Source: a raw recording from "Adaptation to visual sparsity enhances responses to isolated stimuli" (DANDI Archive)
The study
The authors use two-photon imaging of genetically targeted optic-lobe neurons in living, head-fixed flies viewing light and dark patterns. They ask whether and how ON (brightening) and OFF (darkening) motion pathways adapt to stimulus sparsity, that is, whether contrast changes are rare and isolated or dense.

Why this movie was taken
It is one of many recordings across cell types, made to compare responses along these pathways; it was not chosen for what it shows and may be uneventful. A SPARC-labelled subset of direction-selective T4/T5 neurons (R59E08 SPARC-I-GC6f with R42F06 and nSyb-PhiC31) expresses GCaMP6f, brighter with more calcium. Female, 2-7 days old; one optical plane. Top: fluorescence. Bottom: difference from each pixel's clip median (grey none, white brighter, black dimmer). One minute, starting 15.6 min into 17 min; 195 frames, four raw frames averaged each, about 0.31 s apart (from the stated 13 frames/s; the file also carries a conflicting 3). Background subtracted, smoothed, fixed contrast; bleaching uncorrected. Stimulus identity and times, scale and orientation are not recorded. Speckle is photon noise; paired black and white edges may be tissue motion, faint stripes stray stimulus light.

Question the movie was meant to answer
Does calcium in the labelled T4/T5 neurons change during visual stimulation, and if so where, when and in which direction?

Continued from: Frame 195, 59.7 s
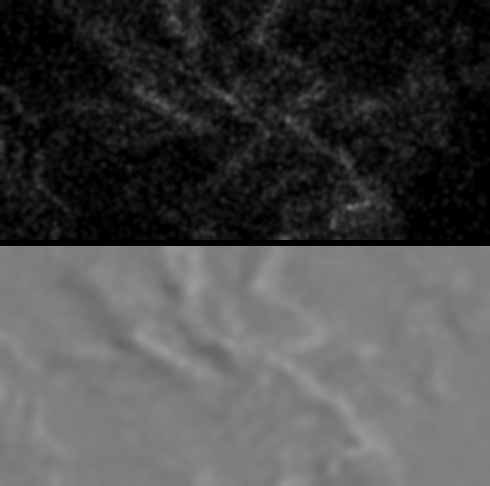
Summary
T4/T5 neurons compute the direction of moving bright (T4) or dark (T5) edges in their dendrites. From other work, preferred motion depolarizes them and raises calcium, which GCaMP6f reports. Here a sparse set of their processes lights up one after another, on tissue that is sometimes moving.

From 0 to about 12 s, a bright neurite, a fainter neighbour, a short process and a lumpy cluster fluctuated on separate schedules, with clear tissue jolts between 2.2 and 4.9 s. The brain shifted most at 12-15.4 s. A branch then stayed intense from 15.7 to 20.6 s beside a short-lived fan, and other processes flared at 20.6-20.9 s. From 21.5 to 28 s the neurons were quiet. A peripheral process and the lumpy cluster rose from 28.6 s; the short process fired at 31.7 s, the bright neurite at 32.0-32.3 s and its neighbour with the patch at 32.6 s. Oblique strands at 39.7-40.3 s preceded a process peaking at 41.2-41.5 s with a lit branch. After quiet to 49 s, the beaded arbor rose at 50.5 s, its hooked part again at 52.6 s and its lower beads with a swollen neurite at 53.2 s, and the central neurite flared at 56.3-56.6 s during movement.

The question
Calcium very probably changes, as rises above a dim resting view in single neurites, followed by falls with time constants of about 0.5 to 1 s. The strongest cases are at 31.7-34.5 s and 40.6-42.5 s: signals rose within one to three frames and decayed smoothly, while the surrounding dim neurites kept their pattern and, at 32.6-33.8 s, the bright neurite kept its width. Rises at 11.1-11.4, 50.5, 53.2 and 56.3 s are plausible but overlap movement; the dip at 2.8 s is movement. Small depth shifts cannot be excluded in one plane. I cannot show that visual stimulation caused any rise, because stimulus times are missing, so adaptation to sparsity cannot be judged.

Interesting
First, neighbouring neurites peaked in sequence within about a second at 31.7-32.6 s, and other sequences followed at 39.7-41.5 s and 52.6-54.5 s. Motion crossing adjacent receptive fields could do this; another recording of sparsely labelled T4/T5 neurons in this dataset shows arbors brightening in turn with little tissue shift. Confidence is moderate for sequential calcium, low for the stimulus. Aligning to stimulus times, with a calcium-insensitive red marker, would test it.

Second, activity was nearly continuous in some neurites until about 12 s and came as isolated bursts after 21 s. This could reflect a change of stimulus, adaptation or chance. Confidence is low; the stimulus record would decide.

Third, the fainter strand and its patch brighten together at 32.6 s, and the patch shows a bright entry point and partial rim at 33.2 and 59.7 s. This could be a cell body with its neurite, or an arbor. Confidence is low; a z-stack with a nuclear marker would decide.

